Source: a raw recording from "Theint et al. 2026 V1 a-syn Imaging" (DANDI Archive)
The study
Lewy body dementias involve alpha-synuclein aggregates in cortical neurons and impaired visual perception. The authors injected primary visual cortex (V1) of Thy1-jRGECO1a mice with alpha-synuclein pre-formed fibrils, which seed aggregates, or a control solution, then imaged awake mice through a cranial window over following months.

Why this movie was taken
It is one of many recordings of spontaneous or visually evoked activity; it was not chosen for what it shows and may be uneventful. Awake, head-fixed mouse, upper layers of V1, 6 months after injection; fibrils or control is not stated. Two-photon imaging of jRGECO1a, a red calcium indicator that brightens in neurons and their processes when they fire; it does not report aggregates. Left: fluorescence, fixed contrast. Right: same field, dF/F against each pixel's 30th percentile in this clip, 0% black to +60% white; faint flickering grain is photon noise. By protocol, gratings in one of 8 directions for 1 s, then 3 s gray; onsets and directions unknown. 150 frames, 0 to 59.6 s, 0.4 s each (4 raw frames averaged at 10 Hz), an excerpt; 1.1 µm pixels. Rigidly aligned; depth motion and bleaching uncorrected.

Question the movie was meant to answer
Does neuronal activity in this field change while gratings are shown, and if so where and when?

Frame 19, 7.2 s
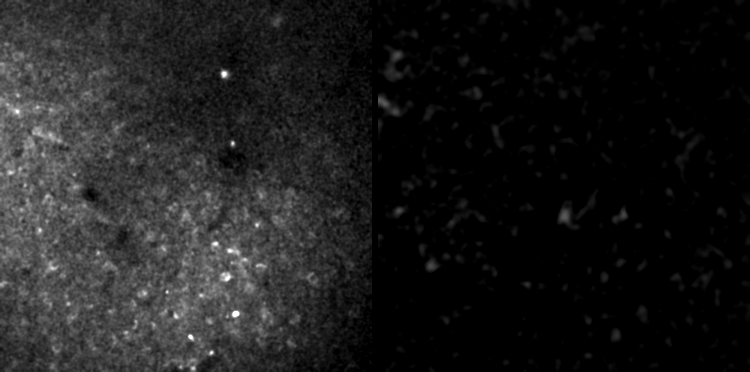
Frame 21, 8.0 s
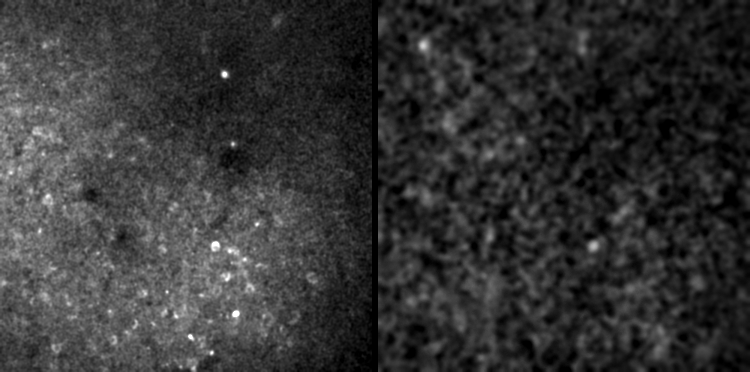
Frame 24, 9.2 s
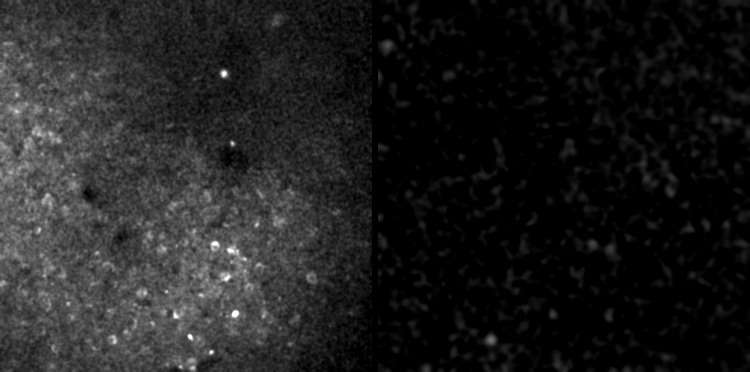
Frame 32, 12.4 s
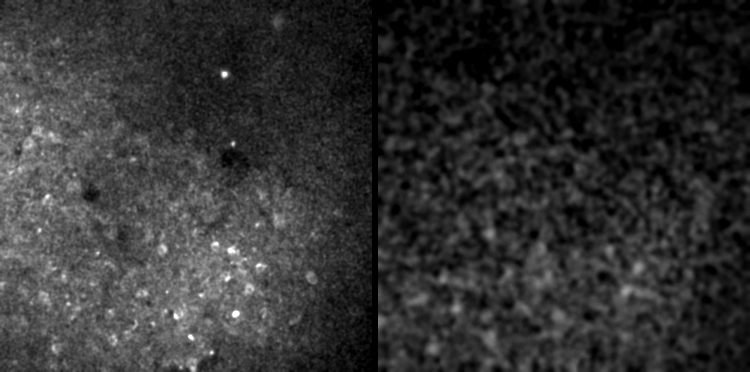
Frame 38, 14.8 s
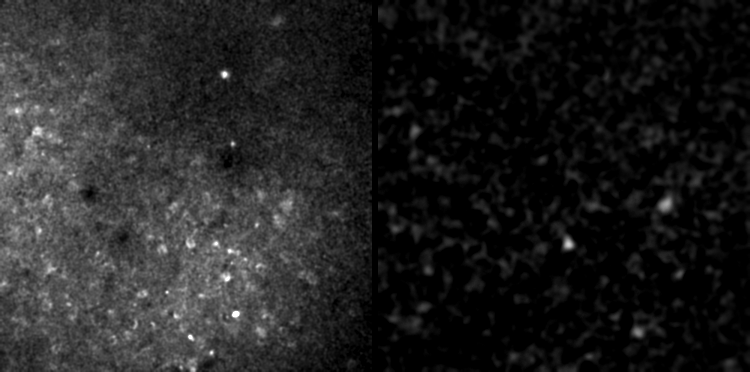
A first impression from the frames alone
Tuned cells recur every third slot (12 s) within each round of eight, as if slots three apart showed neighbouring directions. Seen (frames and notes): numbering slots from 2.4 s, the upper cell of the right pair is active in slots 1, 4 and weakly 7 (2.4, 14.4, 26.4 s), then 9, 12 and 15 (34.4, 46.4, 58.8 s). The soma by the central vessel gap is active in slots 2, 5, 8, then 10 and 13 (6.4-6.8, 18.4, 30.8, 38.8, 50.8 s), most strongly in slot 5. The left-side soma is active at 6.8, 10.8, 38.8, 42.4 and 54.4 s (slots 2, 3, 10, 11, 14), probably also near 22.8 s. The notes treat 12 s matches as isolated facts. A free-running 12 s rhythm would put the right-hand cell at 38.4 s, but it returns at 34.4 s, so the pattern restarts after eight slots. Inference: if the eight directions advance by 135 degrees per slot, slots three apart differ by 45 degrees. These cells would then have ordinary broad tuning over adjacent directions, and slots four apart would be opposite directions. This makes the hidden stimulus order predictable from the cells. The cells were picked by eye, so chance matches are a risk.

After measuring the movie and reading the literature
Cells hint at the hidden stripe order
In this recording all 8 cells that answered the same turn in both rounds of a repeating eight-step stimulus cycle had their next-best response three turns away, as expected if the moving stripes turned by 135 degrees each time and each cell also answers to neighbouring directions.

The decisive check, a stimulus log, is not available; the preprint could not be opened and the record states no order. What follows is inference from the cells.

Two of the three named cells behave as described. The upper right cell fires in slots 1, 4, 7, 9, 12 and 15, and the soma by the vessel gap in slots 2, 5, 8, 10 and 13, three of them weakly. The third fails: the left soma also responds in slots 5 to 8.

The pattern is not a product of picking cells by eye. In 29 blind sites slot patterns correlate at lag 8 (0.36) and lag 3 (0.17, p 0.0002), and the result survives removal of the named cells. Of 43 sites, 8 prefer the same slot in both rounds; in 8 of 8 the second-best slot is three away. Of 2,520 circular orders, the 135-degree step fits best and the 45-degree sequence is next to worst.

The prediction was made before the other movies were opened. Two other mice show the eight-slot repeat at the same raw-frame phase, and 23 of 31 and 7 of 9 repeatable cells respond more at +/-3 slots than at other non-opposite offsets. These two alone rank the 135 ring 11 of 2,520, or 3 when opposite directions count. The spontaneous movie shows no repeat.

Much is weaker than that. The main movie lacks the predicted opposite-direction peak (lag 4 = -0.29). Lag 3 itself is not raised in rec_16236222. In rec_16236219 the repeat is only suggestive (p 0.09, post-hoc phase) and no cell of 9 has its second-best slot at +/-3. The other recording of this mouse shows nothing. The claim therefore covers three of five grating movies.

Processing is unlikely to be the cause. Four-frame averaging gives exactly ten frames per 4 s trial but no 12 or 32 s structure, and the identically processed spontaneous movie lacks the effect. Excerpting does limit it: 14-15 slots give under two full rounds. Temporal filtering biases against short lags, but without it the 135 ring still ranks first in the main movie among orders with no adjacent neighbours.

The best reading is one fixed order with a 135-degree step (85%) and ordinary tuning; bandwidths of about 32-47 degrees are established. A fixed irregular order is the main rival. The nearest opened paper, PMC9789112, used a fixed 45-degree sequence. What remains is a recovered protocol detail, useful for reanalysis but not new biology.

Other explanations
1) Chance or eye-picked cells. Blind ROIs without the named cells give lag 3 = 0.14, p 0.003. <2%.
2) Free-running 12 s rhythm. The right cell has no event at 38.4 s and returns at 34.4 s; lag 8 exceeds lag 3. <1%.
3) Order redrawn each block. Predicts no lag-8 correlation; observed 0.36, 0.30, 0.12 in three movies. <2% for those; cannot be excluded for rec_16236191 and rec_16236219.
4) Sequential 45-degree order. Rank 2,519, 2,430 and 2,519 of 2,520. <1%.
5) Fixed irregular order resembling a 135 step. Not excluded: the best-scoring orders of the two held-out mice share only 4-6 of 8 edges with the 135 ring. About 10-12%.
6) Response suppression or filtering that lowers short lags. Real bias: in silent movies the 45-degree ring also ranks low when high-passed (2,318-2,518 of 2,520). But without high-pass, among the 177 orders with no adjacent neighbours, the 135 ring is 1 (main), 20 and 8 in the others, and 1 pooled. About 2%.
7) Focus, brightness or processing artefact. Whole-field SD 5-8%; signals were surround-subtracted and slot means removed. <2%.

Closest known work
Nearest, opened: PMC9789112, awake mouse V1 two-photon, eight directions in a fixed sequential order of 45-degree steps, wild-type mean tuning width 47 degrees. Same: fixed order, 45-degree sampling, cells of ordinary width. Differs: step of 45 degrees, order known. What is left as new is only the protocol inference for this dataset.
PMC6448874 (opened): eight directions, pseudo-random order unique to each experiment; contrast case.
PMC7092962 (opened): mouse V1 bandwidth 32-43 degrees and low direction selectivity in superficial layer 2/3; fits responses at +/-45 degrees and at the opposite direction elsewhere, but not the missing opposite response in the main movie.
PMC8643497 (opened): alpha-synuclein seeding model with cortical imaging; term search found no grating experiment.
Searches for label-free stimulus-order inference and for the 0/135/270 sequence found nothing relevant; absence there is weak evidence.

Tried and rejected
Pooled-event period scan: 4.0 s best in the main movie, inconsistent elsewhere, and some 4 s folding significance even in the spontaneous movie (p 0.008), so folding alone is not evidence. Matching 8x8 slot matrices between movies by absolute raw-frame slot failed: main vs rec_16236047 r 0.45 (p 0.02) but other shifts did better; main vs rec_16236222 r -0.01. Neighbours plus opposite ranks the 135 ring 7, 2, 69 and 11 of 2,520 in main, rec_16236222, rec_16236047, rec_16236219, worse than neighbours alone for the main and rec_16236047. Adding rec_16236219 to the two held-out mice lowers the neighbour rank to 32 but raises neighbours plus opposite to 1. The +3 over +5 asymmetry is unexplained. rec_16236191 gave no repeat at any phase.

